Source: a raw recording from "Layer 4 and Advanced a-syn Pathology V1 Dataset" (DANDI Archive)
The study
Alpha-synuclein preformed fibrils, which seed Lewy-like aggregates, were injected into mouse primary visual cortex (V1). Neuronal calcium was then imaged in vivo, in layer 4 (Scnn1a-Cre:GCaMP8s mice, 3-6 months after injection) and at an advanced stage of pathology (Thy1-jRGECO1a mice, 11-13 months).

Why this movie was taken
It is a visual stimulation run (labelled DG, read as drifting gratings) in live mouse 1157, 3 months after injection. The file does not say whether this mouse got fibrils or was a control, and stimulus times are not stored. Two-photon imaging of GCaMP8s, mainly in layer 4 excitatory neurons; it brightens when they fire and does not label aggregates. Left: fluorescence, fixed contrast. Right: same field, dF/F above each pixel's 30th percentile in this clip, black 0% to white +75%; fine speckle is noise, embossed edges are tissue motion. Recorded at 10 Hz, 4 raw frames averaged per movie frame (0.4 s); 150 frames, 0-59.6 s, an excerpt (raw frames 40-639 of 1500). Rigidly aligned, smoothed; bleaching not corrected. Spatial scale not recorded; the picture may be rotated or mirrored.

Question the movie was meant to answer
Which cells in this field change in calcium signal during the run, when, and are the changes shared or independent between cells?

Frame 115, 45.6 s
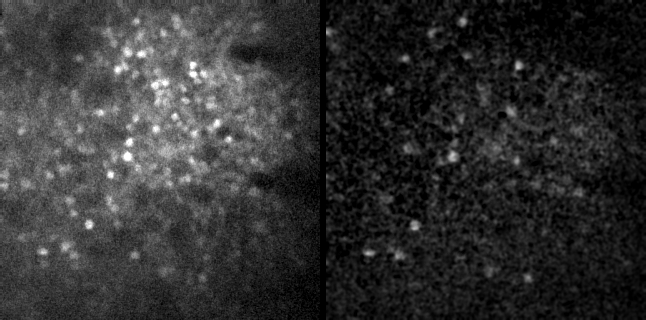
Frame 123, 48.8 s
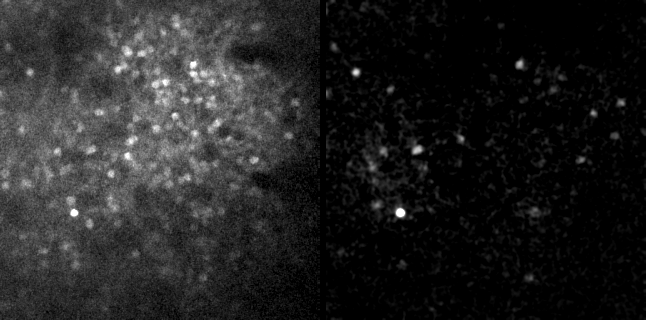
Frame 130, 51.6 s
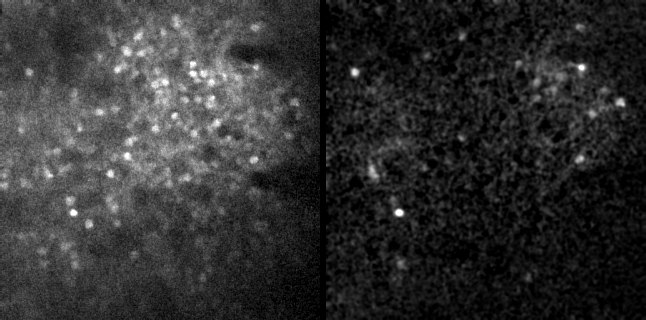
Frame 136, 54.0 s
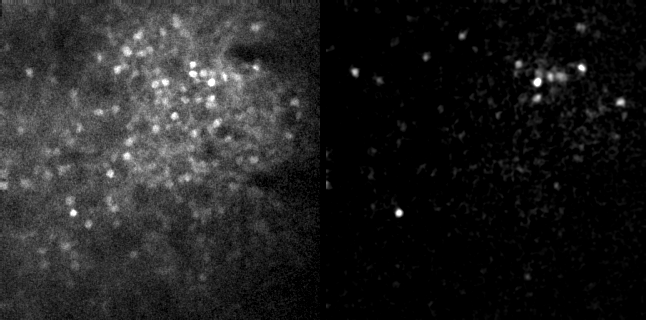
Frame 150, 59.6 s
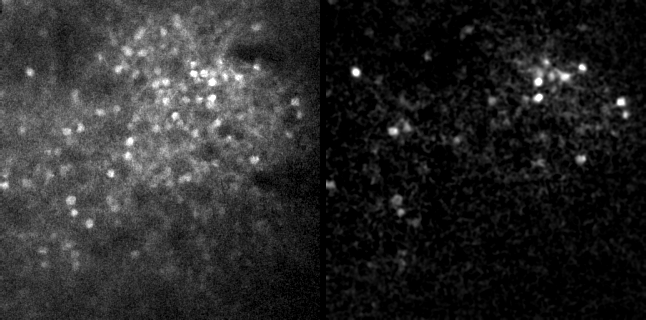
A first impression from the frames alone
A local group of neighbouring neurons ignites together and stays active for about 7 s. Frames: near 52.4 s several adjacent somata and a band of tissue beside the gap rise together. Two neighbouring somata near it are still very bright at 59.6 s, and they stay bright at 54.4 and 57.6 s while the shared signal is almost gone. The same cells stand out in raw fluorescence. Known: nearby mouse V1 neurons usually have mixed orientation tuning, and GCaMP8s decays well within a second, so a tight cluster holding for seconds implies repeated spiking. Inference: shared thalamic or recurrent input, similar tuning, an arousal state, or locally raised excitability. This mouse's treatment is unknown, so a link to fibrils would be speculation.

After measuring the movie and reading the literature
Neighbouring neurons join a field-wide activity switch
Late in this one-minute clip 20 of 229 detected cells in mouse visual cortex became more active, seven of them packed beside a dark gap and thirteen elsewhere in the field, so the apparent local ignition is the densest part of a wider change whose cause this recording cannot show.

What failed or could not be run comes first. Stimulus identity, pupil, running, treatment and aggregates are unavailable, so the cause is untested. I had thought that the repeating stimulus paces this group; the direct test did not support it. An earlier correlation estimate was inflated by its own correction and is replaced here.

What is seen is real activity. Of 16 detected cells in the patch beside the dark gap, seven rise late in the clip by 16-81% of baseline after neuropil subtraction; the other nine hardly change. The cells are visible one by one in raw fluorescence. Drift is small, the gap outline is stable and known motion elsewhere is detected by the same structural measure, although a slight focus change remains possible. Alignment, averaging and excerpting could not create the rise. The excerpt does cut it off, and display clipping makes the brightest cell look steadier than can be known. Less clipped neighbours rise and fall.

The reader was right that the patch starts together: six of seven cells cross threshold within 0.8 s, at 46.4-47.2 s, and tissue signal rises round the patch but not round distant risers. But six of seven then return to baseline at 50 s before a larger rise. And the event is not private to the patch. Over the field, 20 of 229 cells rise, 13 of them elsewhere, and 13 fall. Over 44-60 s the patch cells are as correlated with distant risers as with each other (0.56 and 0.52, p 0.74), with a slightly higher fast correlation inside the patch. Close pairs exceed chance, 16 against 5.8, and this survives correction for the windows scanned.

The best reading, at about 60%, is a change of the distributed set of active cells, densest in this patch. All five other movies show more pattern switching than surrogates, four of them as strongly as here, including both spontaneous runs. Packing of the switching cells appeared in one of the five, from the same mouse three months later, and more weakly. A primarily local event, or a stimulus change alone, is not excluded.

The nearest paper opened, on weak spatial clustering of tuning in mouse V1, already makes local similarity expected; layer 4 eye-preference clusters are known too. What is left is one unaveraged layer 4 event in one mouse. No source paper was found, and any fibril link would be speculation. The full recording with stimulus and behaviour would decide.

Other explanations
A. Grating change or preferred stimulus alone: 17%. For: the 4 s rhythm in DG runs. Against: no shared switch schedule across four DG runs, poor 4 s fit of the patch, spontaneous switches. Needs the stimulus log; cannot be run.
B. Local recurrent or input-driven event as primary, far cells following: 12%. For: 6 of 7 synchronous onsets, local neuropil rise, slightly higher fast correlation. Against: 6 of 13 far cells start at or before 47.2 s, 9 of 16 detected patch cells do not rise. 0.4 s frames cannot order cells finely.
C. Focal-plane shift: 5%. For: cells appear while others fade, slight structural drop. Against: gap and inactive cells stable, return to baseline at 50 s and re-rise.
D. Neuropil spill or display artefact: 3%. Against: gains survive full subtraction, separate somata in raw fluorescence. Clipping explains only the flat top of the brightest soma.
E. Fibril-induced local excitability: 3%. Against: patch cells nearly silent for the preceding 43 s, and before the event their correlation (0.07) lies inside the range of ordinary local groups (95th percentile 0.14). Treatment and aggregates unknown; untestable.

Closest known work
Nearest: PMC4974656 (opened passages), awake mouse V1, tuning similarity falls with distance (length constant 38 um), so V1 is not strictly salt-and-pepper. Left as new: one unaveraged event in a Scnn1a-Cre layer 4 field, where 7 of 20 newly active cells form a patch. Pixel scale is not recorded, so distances cannot be compared.
PMC11861588 (opened passages): clusters of ipsilateral-eye cells in layer 4, also in Scnn1a-Cre mice; an eye-preference map, not a switch in time.
PMC5078743 (opened passages): weak orientation clustering in minicolumns including layer 4, limited to 5-10 um horizontally, anaesthetised.
PMC8376248 (opened passages): coactive ensembles in spontaneous and evoked layer 2/3 activity, some transient; local packing not in the passages read.
PMC8643497 (opened passages): striatal fibrils raised S1 correlations during whisking, not at rest.
PMC5519560 (not opened; abstract opening only): grating-driven neuropil modulation.

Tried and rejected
Withdrawn after rechecking: pacing of the patch by the 4 s cycle; residual correlations 0.68/0.67, because fitting the common signal over the event also gave false pre-event coupling of 0.47 that fell to 0.07 with a pre-event fit; "21 cells fall" at the same threshold as the risers (13 do); the claim that patch onset was not together.
Rejected as main cause: focus or lateral drift, neuropil spill. No earlier occurrence of the late pattern: correlation -0.36 to 0.03 until 46 s. No common stimulus-block schedule in DG runs. The 60 s spectra were too coarse. Packing in mouse 1101 at one chosen time (p 0.023) failed the fixed scan (family-wise p 0.43).

